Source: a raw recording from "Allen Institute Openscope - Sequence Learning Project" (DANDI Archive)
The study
Head-fixed mice on a running wheel passively watch three 2 s greyscale movie clips (A, B, C) while two-photon imaging covers four visual cortical areas at two depths each. Training sessions repeat A-B-C for 50 min, then show random order for 20 min. The study asks whether cortical neurons come to predict a learned sequence, and whether this is common to several areas.

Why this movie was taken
One recording of many, not chosen for its content. Awake female mouse 687158 (131 days, Cux2-CreERT2;Camk2a-tTA;Ai93), third training session on record, 54 min in, after 500 A-B-C repeats. Anteromedial visual cortex (AM), 239 µm deep; GCaMP6f in upper-layer excitatory neurons brightens when a cell fires. Left: fluorescence. Right: same field, dF/F against each pixel's clip median, 0 to +36%; flickering speckle is noise. 142 frames over 59.32 s (about 0.42 s each, 4 raw frames averaged), motion-corrected, smoothed; 1.19 µm pixels. Onsets (s): A 18.8, 40.8, 48.9, 58.9; B 6.8, 12.8, 14.8, 16.8, 20.8, 22.8, 24.8, 34.8, 36.8, 38.8, 42.8, 44.9, 54.9, 56.9; C 0.8, 4.8, 10.8, 26.8, 46.9, 52.9; grey -1.2, 2.8, 8.8, 28.8, 30.8, 32.8, 50.9. Running speed 0 throughout.

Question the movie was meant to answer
Which cells, if any, change in brightness, when, and does this relate to the clips or grey screen?

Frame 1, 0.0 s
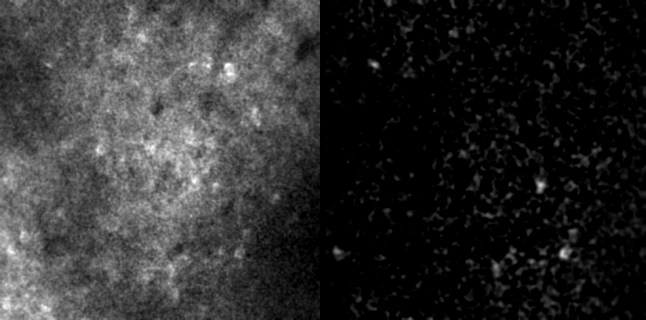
This is layer 2/3 of the anteromedial visual cortex, a higher visual area, in an awake, stationary mouse. Its Cux2-lineage pyramidal neurons carry GCaMP6f. When one fires, calcium enters through voltage-gated channels, the indicator brightens within tens to hundreds of milliseconds, then dims as calcium is cleared. In other mice GCaMP6f lost half its signal in about 0.14 to 0.35 s after a visual response [PMC4177405], so a brief burst may fill only one 0.42 s sample here. The bright haze is mostly neuropil, the tangled dendrites and axons between somata, and the dark patches are probably blood vessels or their shadows. In other recordings, upper-layer firing is sparse, and only small subsets of cells respond to a given image.

After 500 A-B-C repeats, the clips now come in shuffled order with grey gaps, so a cell could be driven by clip content, by a violated expectation, or by internal state.

At this moment the screen has been grey for 1.2 s and clip C is still to come. The population is largely quiet: only a few soma-sized spots stand above their own median, one at the field's edge, two brighter ones in the opposite half and a small one in the upper part. These cells probably fired recently, either spontaneously or in response to grey onset or the previous clip; one frame cannot say which.

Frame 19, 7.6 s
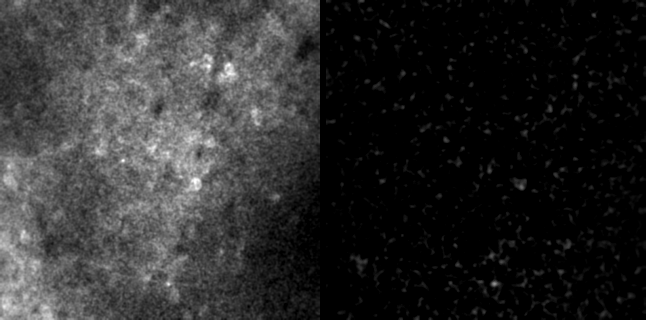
A small set of AM neurons fires in succession during the first half of clip C, then falls quiet. At 0.5 s into C, one habitually visible soma brightens strongly and two smaller spots light up elsewhere. At 0.9 s three different somata, scattered across the field, fire just as strongly while the first group fades, and at 1.3 s another one follows. All are back near baseline by 1.7 s, as expected if each fires a short spike volley and calcium is then cleared.

C may have recruited this sequence, since the strong cells showed no signal before onset. One of the smaller spots was already faintly raised during grey, so spontaneous firing remains possible. The second C does not repeat it: none of these cells is active at any sample, and only a different soma near the centre brightens, 1.0 s into the clip. One C that recruits half a dozen cells and one that recruits almost none argue against a reliable C response.

The field then stays nearly silent from the end of the second C into B. Now, 0.8 s into B, a ring-shaped soma near the centre is faintly brighter, probably indicator in cytoplasm around a dim nucleus. One B presentation cannot establish tuning.

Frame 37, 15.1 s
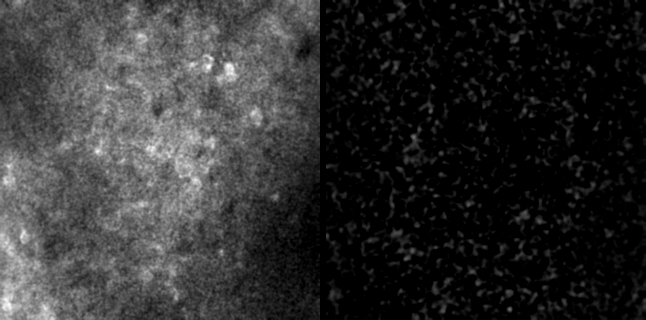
Firing passes among different AM neurons, with no population volley locked to a clip. A few somata brighten late in B, and two more at 8.8 s as B gives way to grey. Two others peak 0.9 s into the grey and are still raised at 1.3 s, so visible activity does not require a clip, though a delayed response to B's offset is possible.

The field is nearly silent for the first 0.6 s of the third C. The strong cell seen about 0.5 s into the first C does not reappear, which weakens the idea that C drives it reliably. From 1.0 s into this C an upper-field soma with a diffuse halo, probably surrounding neuropil or a process, lights up and keeps returning until 14.7 s, deep into the next B. A late C scene cannot therefore be its only drive.

That B brings a pause at 1.1 s, then one of the livelier moments so far: at 1.5 s about five sites are bright together, including a compact upper-field soma, weak earlier in the clip, and one in the lower field. All are quiet again 0.3 s into another B. Such on-off switching within single samples is compatible with brief bursts and fast calcium clearance. The ring-shaped cell does not repeat its faint B signal.

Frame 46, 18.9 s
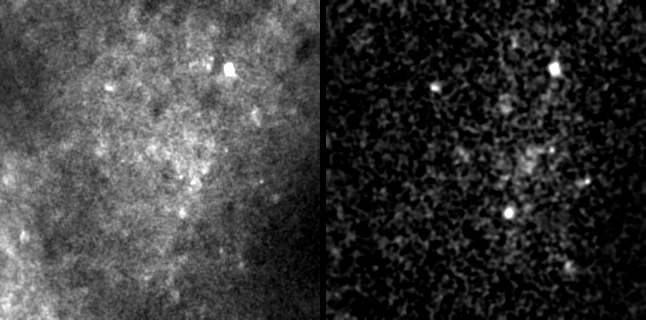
One AM neuron fires almost without pause across two B clips, and others join before A begins. It is the compact upper-field soma that already fired 1.5 s into the previous B. It is silent 0.3 s into this B, bright from 0.7 s, shrinks from 16.8 to 17.2 s, strengthens again 0.9 s into the next B and fades by 18.9 s. A signal lasting over 3 s with a rebound probably reflects repeated spike volleys rather than slow clearance from one burst. It has now fired in three Bs in a row, twice from mid-clip, so B content may drive it; its latency varies, however, and sustained internal drive would look similar.

At 18.9 s, about 0.1 s into A, two other somata are strong and a diffuse central patch rises with two small features beside it, probably neuropil and processes receiving shared input. The lower of these somata has been raised since 17.7 s, in mid-B, and only becomes stronger, so A did not start it. The other is faintly raised at 18.5 s. Because each sample averages about 0.4 s, a fast response to A could add to this, and so could a change in arousal, though the mouse is not running.

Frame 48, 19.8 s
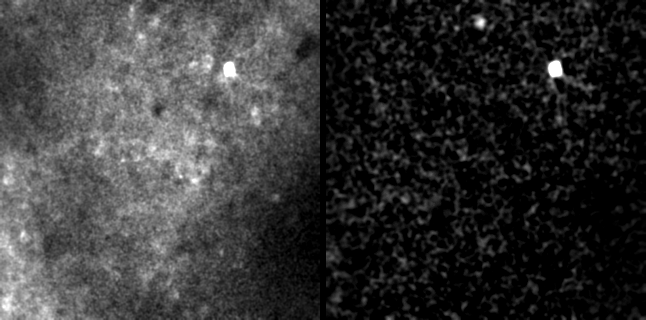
The shared activity around A's onset collapses, and firing narrows to two AM neurons. By 0.6 s into A, the small spots seen at 18.9 s are gone, the lower of the two strong somata is nearly back to baseline, and the central neuropil keeps only a faint glow. This suggests a brief volley followed by fast calcium clearance, and argues against sustained drive by A or a lasting rise in arousal. Slight movement in depth could exaggerate such simultaneous dimming.

As that group fades, a soma near the upper edge of the field fires, then weakens by 1.0 s into A. The other strong soma dips and then rebounds brighter than before, so it must have received a second calcium influx, probably a new spike burst. Faint strands beside it could be its dendrites, but they barely exceed the noise. This cell also has high resting fluorescence, perhaps from strong indicator expression or frequent firing. Mid-clip A content may drive the second burst, but this is the first A presentation, so spontaneous firing fits equally well.

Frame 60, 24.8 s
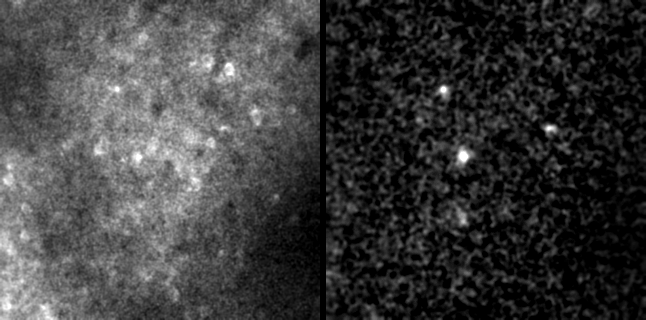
AM firing again passes between different neurons, with quiet spells in between. The strong soma seen during A has nearly returned to baseline by 1.8 s into A, so its second burst has ended and calcium is being cleared. One small spot toward the opposite edge is active then, and the field is almost silent 0.7 s into the next B.

At 1.1 s into that B, the upper-field soma that fired through the two Bs before A is active again, weaker, and still raised at 1.5 s. This is the fourth B in which it has fired, always present by mid-clip, so a B preference is plausible. A soma near the lower edge joins it strongly at 1.5 s and has nearly faded by 0.3 s into the following B. The central neuropil patch rises again around this boundary, at 22.7 s.

From 0.8 s into this second B, a soma near the centre that had been only modestly active at 18.1 s fires hard. Its halo is probably surrounding neuropil or out-of-focus fluorescence. It declines over about 2 s, remaining clear at 24.8 s, when two small spots join it. So long a decline probably includes continued spiking. The upper-field soma stays silent in this B, so its preference is not reliable.

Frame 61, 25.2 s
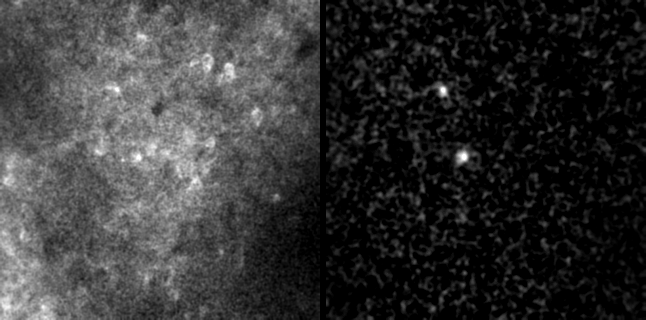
Two AM neurons keep their calcium raised into the third B in a row, while the rest of the active group drops out. The central soma is only slightly dimmer than at 24.8 s, and the small spot above it is nearly unchanged. The spot on the opposite side has vanished, and the faint patch below has sunk into the noise. Calcium clearance after a brief volley could account for the losses within 0.42 s. The two survivors probably fired more spikes or started with a larger calcium load; one step cannot separate these. A small shift in focal depth could exaggerate the difference, since the background has dimmed slightly too.

No new cell lights up 0.4 s into B, so this onset recruits no visible early response here. Because both survivors were already active as the clip began, their signals are more likely carried over from the previous B than started by this one, although B could be prolonging them.

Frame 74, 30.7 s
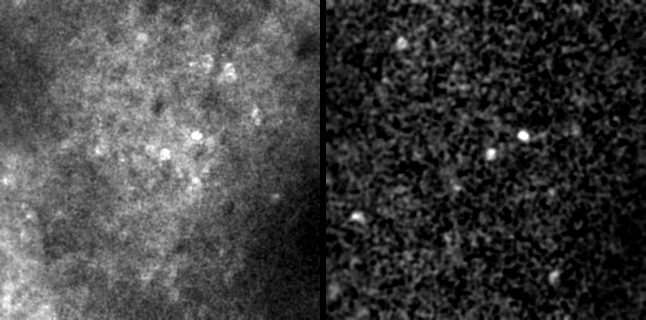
The AM network goes from sparse firing during clips to near silence, then recruits several neurons together late in a grey slot. The two cells carried into B do not persist: the upper one is gone by 1.3 s and the central one is nearly faded, while two others fire at the field's edges. Activity is almost absent as C starts. One compact, probable soma brightens 1.0 s into C, and at 1.4 s a different, stronger soma fires nearby with a weaker rise around the habitually bright cells. Both have cleared by 1.8 s.

Grey onset recruits little, and the field is almost silent at 1.1 s. A single soma fires strongly at 1.5 s, and by 1.9 s two central somata are active, with weaker spots scattered elsewhere. None of these is a C-active cell, so this is new calcium entry without a clip on screen, probably from spontaneous or internal drive. Anticipation of the next clip is possible but untested. Fluorescence rises by about 5% across the whole field in the same step, while resting structure keeps its contrast and position. A shared rise in neuropil calcium therefore fits better than a large focal shift, although a small one cannot be excluded.

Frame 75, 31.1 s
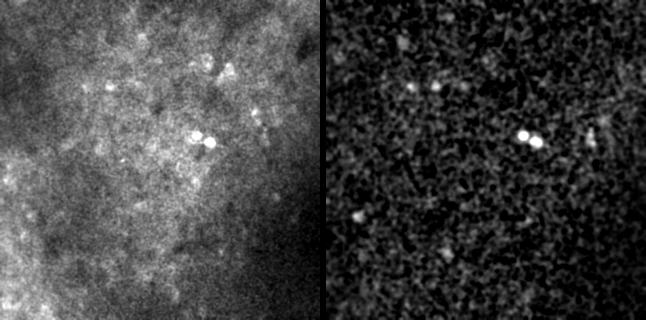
Spiking moves from cell to cell within AM while the screen stays grey. The second grey slot began at 30.8 s with no change of image, so this turnover probably reflects spontaneous or internal drive, although a delayed response to the end of C cannot be excluded. One of the two central somata stays strong, suggesting further spikes. The other, about 43 µm away, falls to background, and a previously silent soma touching the survivor, about 17 µm from centre to centre, becomes equally strong. Local excitation or shared input could recruit such a neighbour, but proximity alone shows neither.

Two spots in the upper field and an elongated one toward the edge also appear, the latter perhaps a small soma with a process. One of the upper spots is the neuron that fired through earlier B clips, so it can also fire during grey. Two other spots fade or vanish, while the one near the opposite edge persists, dimmer.

Losing a strong signal within 0.42 s is ordinary for GCaMP6f, whose half-decay was about 0.14 to 0.35 s in other mice [PMC4177405]. Resting structure in the field keeps its contrast, so the exchange most likely reflects which cells spike.

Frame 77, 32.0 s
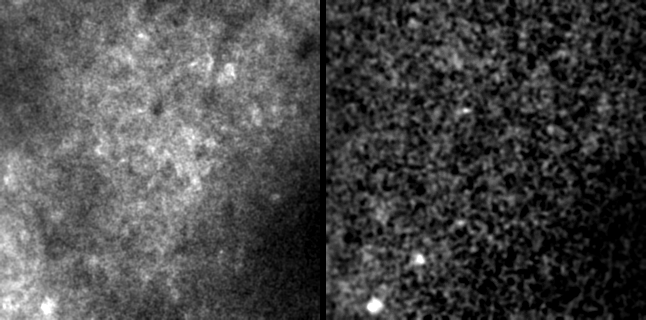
AM firing keeps moving between single neurons or small groups as the screen stays grey, with no cell sustaining activity. By 0.8 s into the second grey slot, the two adjacent central somata have lost nearly all their signal. Their outlines remain visible as faint rings, so loss of focus alone does not explain the drop; their spiking probably stopped and calcium was cleared quickly.

Meanwhile the elongated cell toward the edge, only faintly raised at 31.1 s, fires hard. Its tapered shape suggests a soma with the base of a dendrite. It was the only strongly active cell then, and by 32.0 s it is silent, while two previously quiet, probable somata near a lower corner brighten. The habitually bright rings also blur by 32.0 s, so a focal shift may exaggerate this last exchange.

With C over for more than 3 s, a simple offset response is unlikely, and spontaneous or internal drive fits better. Nothing here shows that one group triggers the next.

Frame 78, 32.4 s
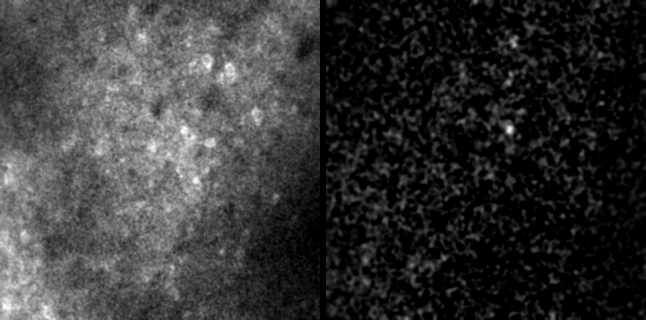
The AM field falls nearly silent 1.6 s into the second grey slot, with one cell newly bright. The two strong spots near the lower corner, which I took for firing somata, and a small spot in the upper field are all gone after 0.42 s. GCaMP6f can clear most of its signal in that time after a short burst, so their loss does not count against firing. The habitually bright ring-shaped somata do sharpen in this step and the background falls from about 6% to 1% above normal, so a small, local shift of the imaging plane may contribute, but the resting structure of the whole field barely changes.

A compact soma just above the centre now rises above its median and also stands out in raw fluorescence. It is the cell that brightened 1.0 s into C at 27.8 s. Its return at the same place without a clip identifies it as a neuron that fires in both conditions, so C cannot be its only drive. Fainter spots above it barely exceed the noise.

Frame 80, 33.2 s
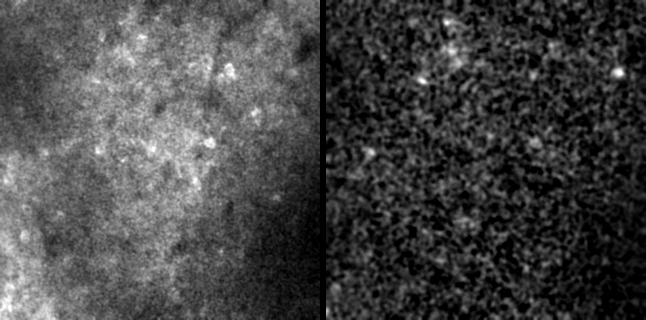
AM quiets almost completely as the second grey slot runs into the third, then several scattered sites brighten together 0.4 s into that slot. The soma that rose at 32.4 s is gone by 32.8 s, leaving only a faint patch in the upper field. By 33.2 s that patch has become a compact spot, joined by a diffuse cluster above it and by spots toward two opposite edges.

The screen has been grey since 28.8 s, so no image change can drive this; spontaneous or internal input could, and the diffuse cluster may be neuropil. The compact upper spot grows over two samples, and one edge spot lies where a soma fired during the first C, which favours neurons returning to activity over new structures drifting into view. Fluorescence also rises by about 6% across the whole field, as it did at 30.7 and 32.0 s. Resting structure dims by no more than about 4% and does not move sideways, so synchronous neuropil activity is the simpler reading. A small shift in depth, perhaps from a body movement without running, could still add to it, because no static marker is available.

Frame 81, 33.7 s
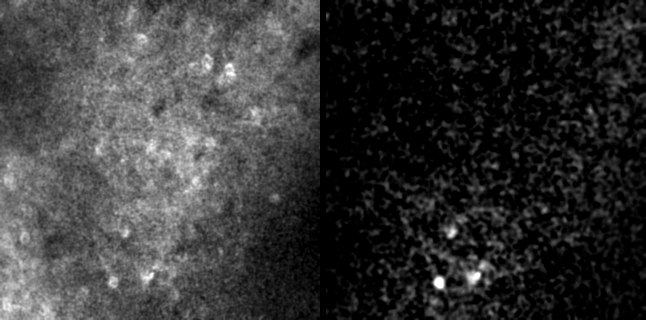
Three AM sites near the lower edge become active together 0.9 s into the third grey slot, most likely neurons firing without a clip. Two strong, soma-sized spots and a weaker one above them were not evident at 33.2 s; all three now stand out in raw fluorescence too, one as a small ring like a cell body with a dim nucleus. One of the strong ones occupies the place and shape of the lower-edge soma that fired 1.5 s into B at 22.3 s. It is therefore a neuron that can be active in B and in grey, and not merely a structure carried into focus. No image has changed since 28.8 s, so spontaneous or internal drive fits.

Every spot from 33.2 s, compact or diffuse, has meanwhile vanished within 0.42 s. That is fast but possible after brief bursts, given GCaMP6f clearance. The whole-field rise collapses to about 1%, with one upper quadrant about 1% below its median, while the ring-shaped somata sharpen. A small tilt or shift of the plane may accompany the change, but it is not needed to explain the recurring lower-edge cell.

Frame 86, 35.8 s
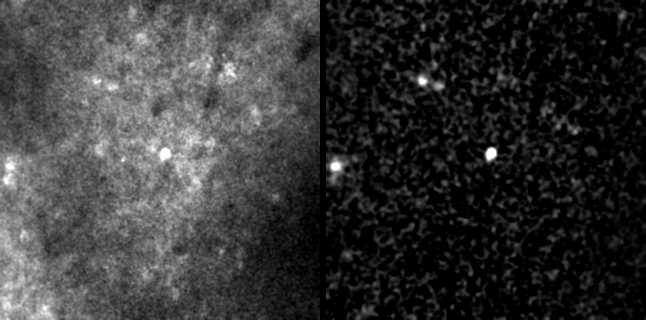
Soon after B replaces grey, AM neurons fire in succession, and one near the centre produces one of the clearest responses so far. About 0.5 s into B, a soma at the field's edge is strongly active, with shorter-lived spots in the upper field. It holds its signal to 1.0 s, probably from continued spiking or slow clearance. By then the central cell, absent 0.42 s earlier, is among the brightest objects even in raw fluorescence. Refocusing alone is unlikely to explain that, so a strong spike burst is the better reading, and a pair in the upper field also lights up.

B or the change from grey could drive these cells, but neither is required. The central cell is the one that fired late in grey at 30.7 s and then fell silent, and the brighter member of the pair was active in grey at 33.2 s. Their firing here may therefore continue spontaneous activity.

The sites near the lower edge persist at 34.1 s, which favours real firing, then vanish by 34.5 s, within the clearance time of the indicator. One other spot appears only 0.1 s into B, probably too early for a visual response, although each sample averages about 0.4 s.

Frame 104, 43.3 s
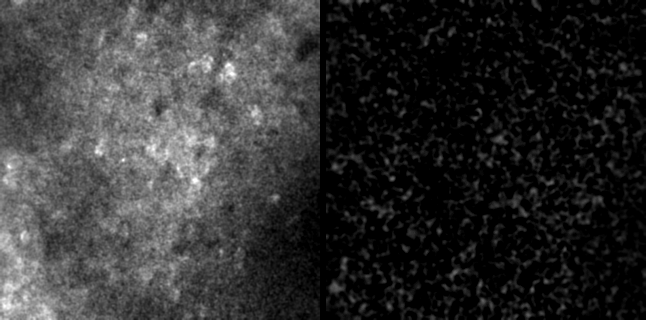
AM neurons fire one or two at a time through two more Bs, then the field falls almost silent as A plays. A habitually visible soma becomes strong 1.8 s into the first B and stays so 0.2 s into the second, when a small soma just beneath the brightest resting cell joins it. Its firing therefore began in the earlier clip. It is the same cell that fired 0.5 s into the first C, so it is not specific to B. A faint strand between the two may be a dendrite, but shows no connection.

As they fade, a soma near the upper edge fires 0.6 s into the second B. One at the field's edge follows at 1.5 s, probably a neighbour of the earlier edge cell. A soma near the centre then bursts at 1.9 s, bright even in raw fluorescence, and is gone by 0.3 s into the third B, which recruits only weak spots.

A begins in near silence. The soma that fired through the first A shows no response at any sample; only a ring-shaped soma near the centre rises, 1.7 s into the clip. No clear activity follows by 0.5 s into the next B. Different cells in successive Bs, then almost none, weaken the case for reliable tuning, and stable resting outlines make loss of focus an unlikely cause of the silence.

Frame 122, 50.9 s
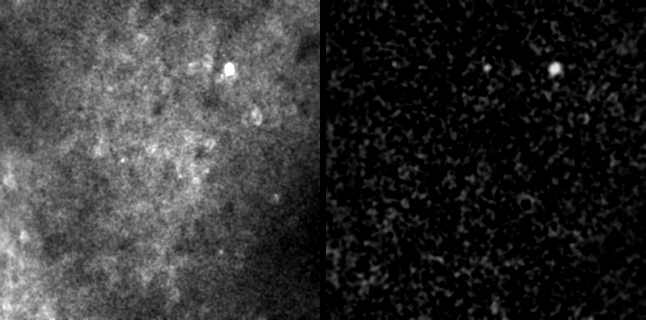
AM firing recovers from a quiet spell during two Bs and C, and ends with the brightest resting neuron bursting twice in A. At 1.4 s into the first B a soma near the lower edge fires. It is the ring-like cell active in grey at 33.7 s, and it returns three times at lower strength by 1.4 s into the second B, when a central soma also fires.

At 1.8 s into that B another soma fires strongly and is equally strong 0.2 s into C, so its burst began in B. It is gone at 0.6 s. By 1.5 s into C a spot about 10 µm away is bright, probably a neighbour, with others near the centre and in the lower field. The one at the upper edge is the soma that also fired early in the first A.

At 0.7 s into A, the bright ring-shaped soma fires hard. It drops to baseline by 1.6 s, then brightens again at 50.9 s, so it probably fired two separate bursts. It did the same in the first A, yet stayed silent through the second. A may drive it intermittently, but two of three presentations could be chance. Grey begins only now, too late to explain it.

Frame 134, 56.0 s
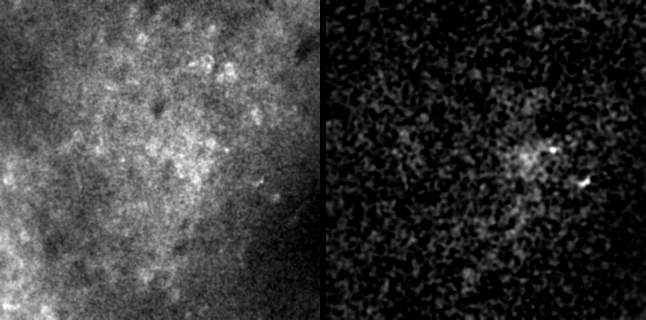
AM neurons fire during grey, fall nearly silent through C, then show a local, diffuse rise midway through B. The habitually bright soma loses its signal as two compact spots, one near the centre and one in the lower field, become strong 0.8 s into grey. The central spot is still bright at 1.7 s, suggesting continued spiking, with an adjoining patch that may be a neighbour or its processes. These signals appear in raw fluorescence beside stable resting somata, favouring firing over refocusing. Delayed grey response and spontaneous drive both remain possible. The soma that fired 1.0 s into C at 27.8 s is active late in this grey, as it was in grey at 32.4 s, and fades as C starts. It then stays silent through C, so C does not drive it reliably.

Little else is visible through this C, from which the strong cells of the first C are again absent.

At 1.1 s into B, the central haze rises by about 10% relative to the field, probably neuropil calcium from shared input. Two small bright features, one elongated, appear with it. The same patch and the same two features lit together around A onset at 18.9 s, so this looks like a recurring assembly of processes, perhaps dendrites or axons of one cell or group. A focal shift is a less likely explanation.

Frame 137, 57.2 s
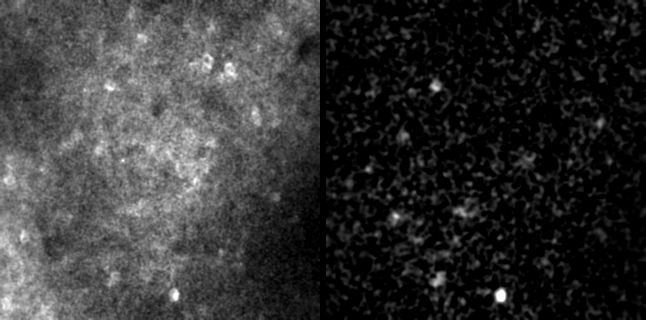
One AM neuron near the lower edge of the field fires strongly late in B, a convincing single-cell event. Its soma appears 1.5 s into the clip, is much stronger by 1.9 s, and stays bright, though smaller, 0.3 s into the next B. This rise over two samples fits a spike burst building up calcium, with clearance beginning as the clip changes. It stays compact and bright in raw fluorescence while the background changes, so refocusing is unlikely. A soma near this edge also fired 1.5 s into an earlier B, but it lies about 38 µm away and is a different cell. This neuron has been quiet in every other B so far, so a late B scene does not drive it reliably.

The central haze fades over 0.8 s, while the two small features beside it vanish within 0.42 s. Thin processes can clear calcium that fast, so this does not argue against dendrites or axons.

Several weaker, probable somata appear just after the second B begins. One is the upper-field neuron that fired in four earlier Bs, and another is the ring-like lower-edge cell last seen at 46.3 s. Their return to known positions favours firing over a focal shift.

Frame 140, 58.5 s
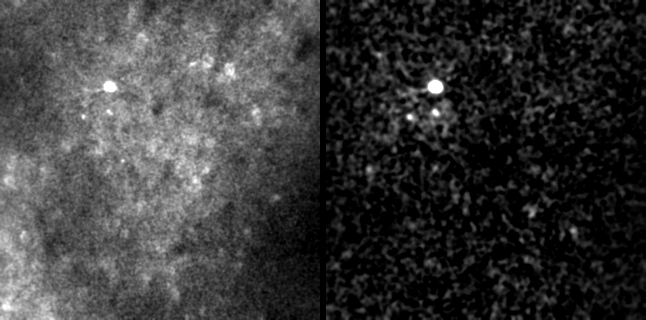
The upper-field AM neuron that fired through several earlier Bs fires repeatedly through this one, ending in one of the strongest somatic signals of the clip. It is faintly raised 0.3 s into B, strong at 0.7 s, slightly weaker at 1.2 s and far brighter at 1.6 s. A dip followed by a larger rise suggests a second, heavier spike burst, not slow clearance. A thin process beside the soma now stands out, probably a dendrite filled with calcium by back-propagating spikes. Two small new spots nearby, amid raised haze, may be other dendrites of this cell or separate structures.

This is the fifth of fourteen Bs in which the neuron has fired clearly. Outside B it fired alone only once, weakly, during grey. B content may therefore raise its chance of firing, but nine Bs brought no clear response, its timing within the clip varies, and three of the active Bs were consecutive, so a long internally driven episode could also produce this bias.

Another soma toward the field's edge peaks at 0.7 s and fades over the next two samples, as expected for clearance. The lower-edge soma loses nearly all its signal by 0.7 s, also within the indicator's clearance time.

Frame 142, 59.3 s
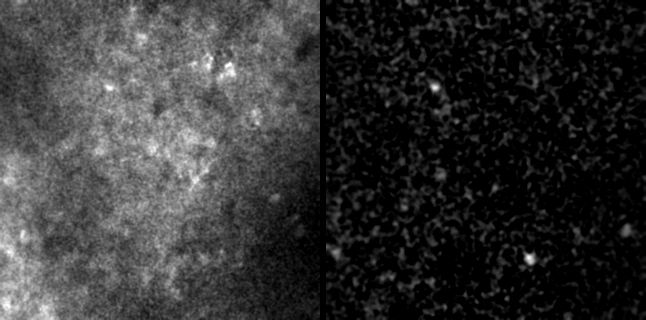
The upper-field AM neuron stops its heavy firing as B gives way to A, and its calcium clears. Its soma is still strong at 58.9 s, right at A onset, and only weakly raised by 59.3 s. This stepwise fall fits GCaMP6f decay after the late-B burst. Of the two small spots beside it, one vanishes by 58.9 s while the other fades with the soma, so only the second remains a good candidate for its dendrite.

A probable soma further down brightens at 58.9 s, too early for A to drive it, and largely clears by 59.3 s. It is the cell that fired across the B-to-C change at 46.7 to 47.1 s. A compact spot in the lower field then appears 0.4 s into A. It could be an early response, but it was also active 1.5 s into C at 48.4 s, so it is not specific to A. The brightest resting soma is not active yet, but only the start of this A is recorded.

Over this minute, individual AM neurons fire sparsely during clips and grey alike. Several recur at the same place under different stimuli. The upper-field cell favours B and the brightest resting soma favours A, but neither responds on every presentation, so weak tuning is possible and reliable tuning is not shown.

